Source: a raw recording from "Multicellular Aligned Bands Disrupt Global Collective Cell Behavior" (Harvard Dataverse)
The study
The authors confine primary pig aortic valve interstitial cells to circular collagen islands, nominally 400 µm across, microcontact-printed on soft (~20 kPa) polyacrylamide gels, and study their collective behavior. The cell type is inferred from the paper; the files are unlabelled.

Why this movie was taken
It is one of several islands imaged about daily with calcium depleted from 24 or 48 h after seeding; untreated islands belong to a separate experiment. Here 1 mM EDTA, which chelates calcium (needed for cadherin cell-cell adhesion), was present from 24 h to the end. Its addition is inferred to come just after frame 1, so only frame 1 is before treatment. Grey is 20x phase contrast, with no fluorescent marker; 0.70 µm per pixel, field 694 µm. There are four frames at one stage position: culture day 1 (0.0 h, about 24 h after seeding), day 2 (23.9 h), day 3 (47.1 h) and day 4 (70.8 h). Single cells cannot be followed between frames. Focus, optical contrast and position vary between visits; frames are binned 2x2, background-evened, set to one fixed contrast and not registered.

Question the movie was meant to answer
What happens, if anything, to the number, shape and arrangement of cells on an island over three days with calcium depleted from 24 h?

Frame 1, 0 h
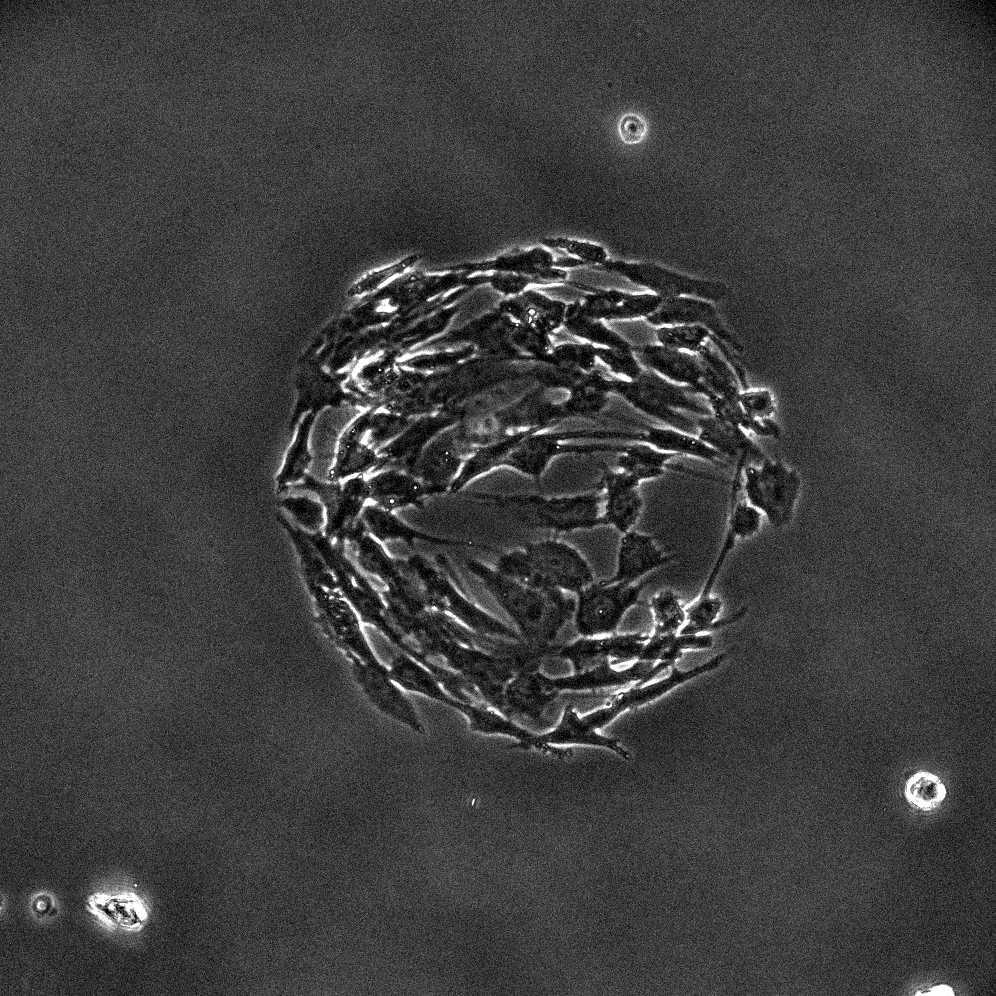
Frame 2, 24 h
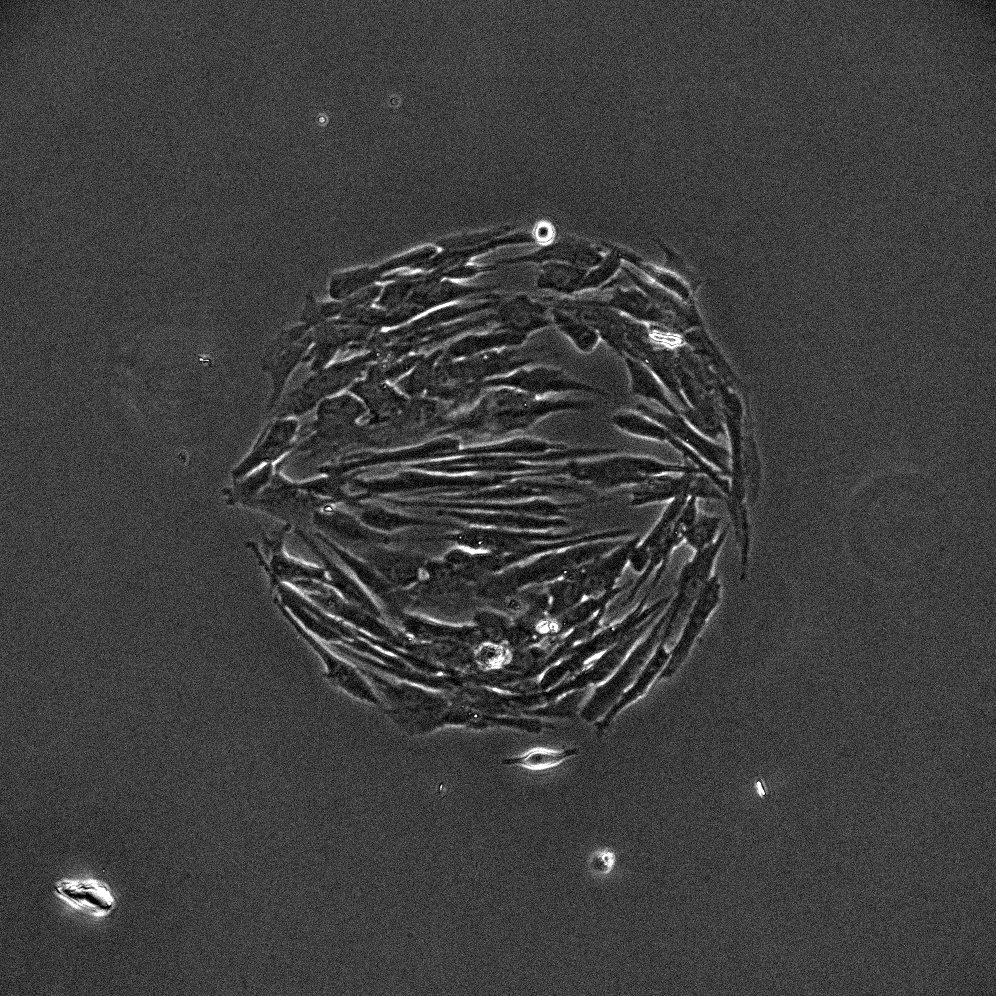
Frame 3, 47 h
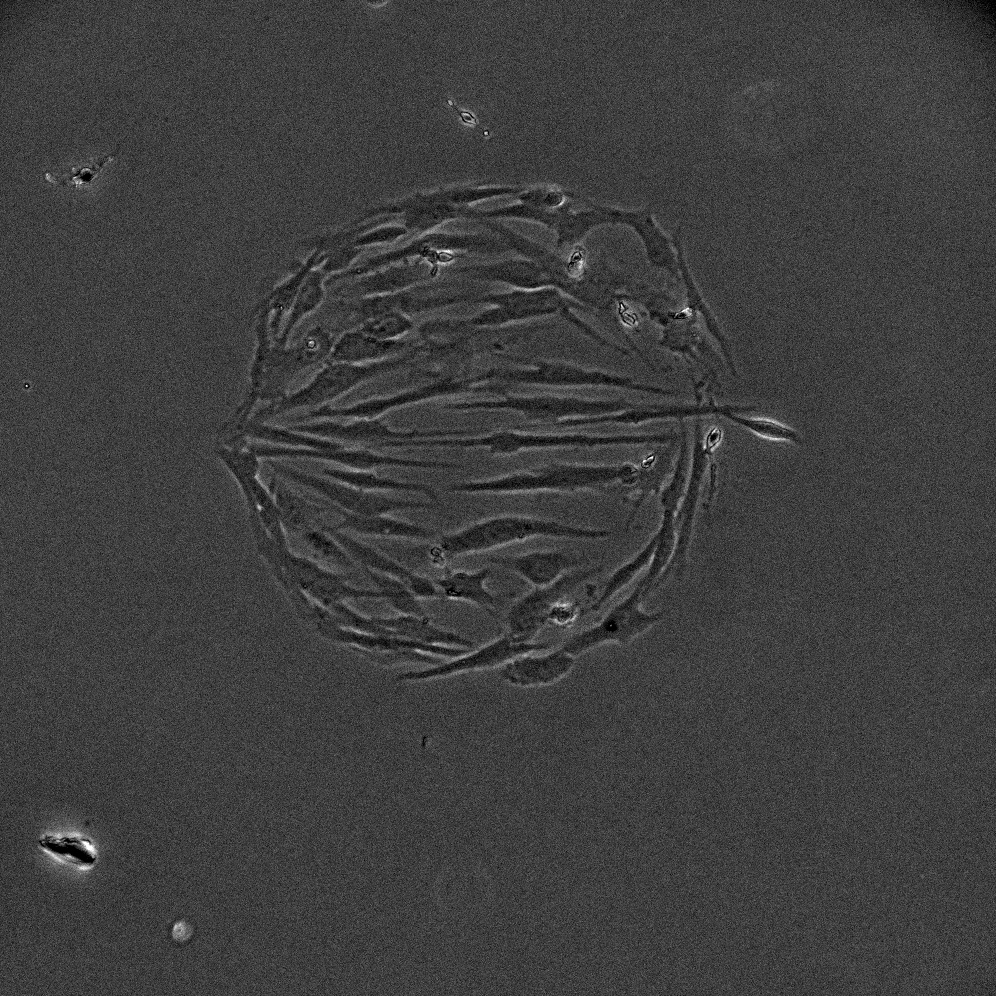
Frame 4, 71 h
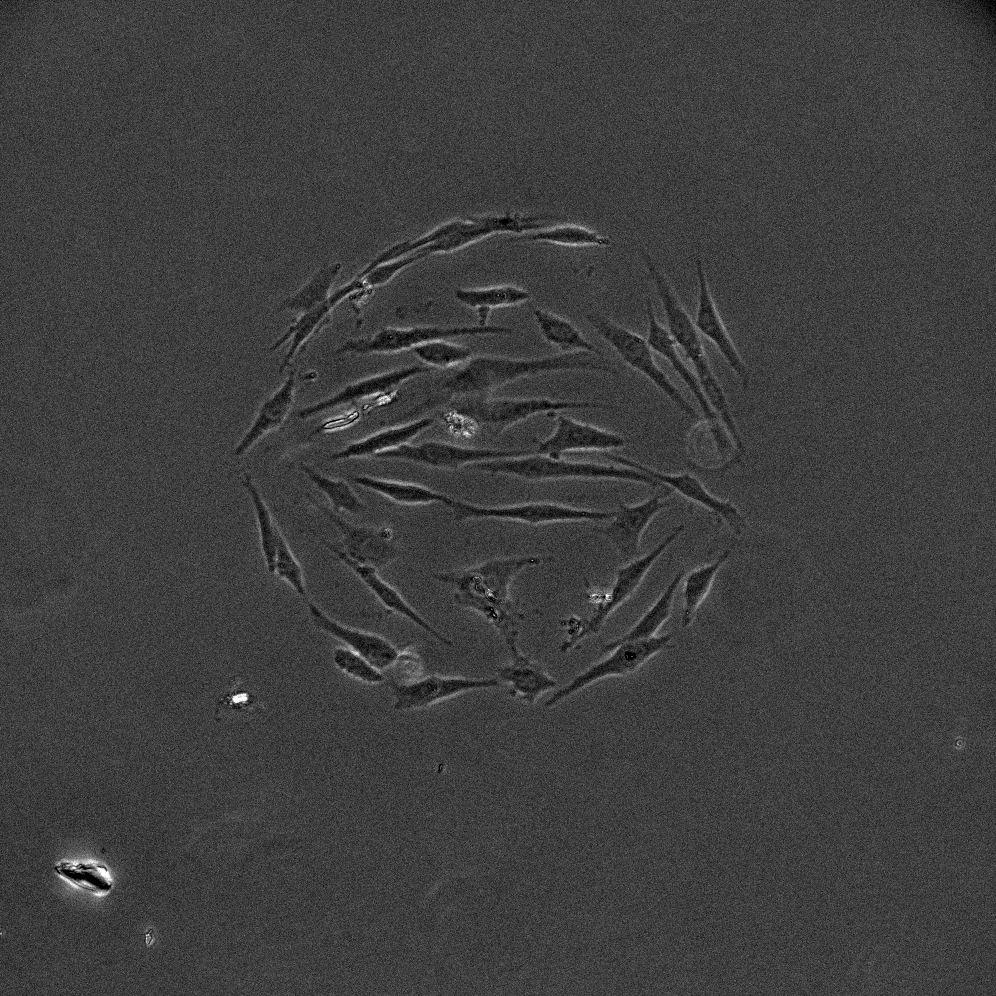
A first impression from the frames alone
The left pole stays pinned at almost one spot while the cells around it change. Cells meet at a node on the left margin at 0 h. At 24 and 47 h the files and both rim arcs converge there, and the outline comes to a small corner. At 71 h the two remaining rim arcs still point to about the same place. By eye, the pole keeps its position relative to the island centre to within roughly 10-20 µm. A stationary piece of debris below and left of the island keeps a nearly constant offset too, so the island has not rotated. Poles in a circular nematic can in principle sit at any angle. One fixed point therefore suggests a local cause, such as a print irregularity, aligned collagen or strong early adhesions. This is more specific than persistence of the overall axis.

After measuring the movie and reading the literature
One convergence pole holds its place three days
On a small round patch of heart-valve cells, the rim point where the cell rows converge was found within about 25 µm of the same place on four daily visits while cells thinned out; two of five other patches also kept a point this steady, and what holds it there is untested.

The tests that would name a cause cannot be run on these files: there is no image of the collagen print, no matrix or adhesion stain, no reseeding, no continuous imaging and no untreated island. What follows is about position; the mechanism is inference.

The island is a disc of elongated valve cells lying along its rim and, in the middle, running in files from side to side. Such a pattern has two places where rows converge. The first reader noticed that the left one seemed not to move.

In this one island it stays put at four of four visits. I aligned frames on a mark below the island and checked them against the debris; the error is about 2 µm and rotation is under about a degree. The pole lies at 181, 181, 181 and 178 degrees, and a freely placed focus moves by at most about 23 µm. It is weaker on the first day, before EDTA, with a near-equal rival peak near 270 degrees. At 71 h the tip is a gap flanked by two rim cells. The opposite pole spans 24 degrees.

The reader's claim that this is more specific than axis persistence survives: frames from other islands turned to this island's daily axis never gave so steady a pole (0 of 1500). That null does not include inheritance of the surrounding pattern, so it does not show a local cause.

Only two of five other islands have a pole within 6 degrees, at other angles; one of these also clears the axis-matched null. Three of five have best ranges of 15-18 degrees, no better than chance by range. One of those lost its axis altogether. I therefore claim no general rule, and no effect of calcium depletion.

A print spur is disfavoured but not excluded: circles fitted per frame hint at a bulge of up to 10 µm, yet it does not repeat in fixed coordinates, and a larger bulge elsewhere carries no pole. Faint texture at the pole lies within the range of other gaps.

Processing (binning, background evening, fixed contrast) acts alike on the whole frame and could not place a pole; halo does weaken frame 1. Daily sampling could hide movement and return between visits.

The best explanation, at about 65%, is slow inheritance of direction from rim, neighbours and probably matrix; a local matrix or adhesion cue remains possible. Two poles for spindle cells in a disc is known (PMC8767198), as is matrix memory (PMC6816557). What is left as new is one pole's measured steadiness against its partner. The source paper could not be read.

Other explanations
1) Local aligned collagen, deposited matrix or long-lived adhesions at the pole (about 20%; can overlap with inheritance). For: left pole steadier than the right and than the axis-matched null; faint texture in the cell-poor pole gap at 71 h (SD 5.4-6.7 versus 3.1-3.2 outside). Against: other interior gaps span 3.4-9.0, and the texture may be thin cell sheets or halo.
2) Print irregularity or spur (about 10%). For: with a circle fitted per frame the outline dips near 160-166 degrees in all four frames and bulges by up to about 10 µm near 176-184 in frames 2-4; a small corner is visible. Against: in fixed coordinates the outline at 180 degrees is 0, +8, -8, +6 µm; whole outlines correlate only -0.24 to 0.39 between days; a larger bulge near 45-55 degrees in frames 1-3 carries no pole. Cells converging there could make the corner, and frame 4's outline is incomplete, so this is disfavoured, not excluded.
3) The same cells remain: cannot be tested, cells are not followed between days.
4) Drift, rotation or misregistration (under 3%): excluded by two landmarks.
5) Chance, after choosing among poles and six islands (under 4%): p = 0.006 for range before correction, 0 of 1500 for height.

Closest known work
Nearest: PMC8767198 (opened), which reviews Duclos et al. 2017: spindle-shaped cells in a disc, aligned along the edge, form exactly two +1/2 defects at equal distance from the centre. Same: the two-pole pattern. Different: equilibrium theory; the passages read do not follow one defect's angle over days or during cell loss.
PMC6816557 (opened): fibroblasts follow earlier matrix, a temporal 'memory', but can revert by days 3-4. Same: orientation persisting through matrix. Different: no islands, poles or EDTA.
PMC10372565 (opened, passages only): ridges impose defects on fibroblasts. Different: engineered topography.
Duclos 2017 itself was not opened.
Left as new: a measured angle for one pole over three days of thinning under EDTA, and its difference from the opposite pole, in one island.

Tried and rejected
My first draft said that all five other islands keep a pole; the null in a check cut this to two of five. It also called the pole mostly explained by axis persistence; the axis-matched null went against that. A first orientation script returned no output and was rerun at half resolution. The outline test for a spur did not repeat between days. Pole-gap texture was not separable from other gaps. A last literature search was refused at the search limit.

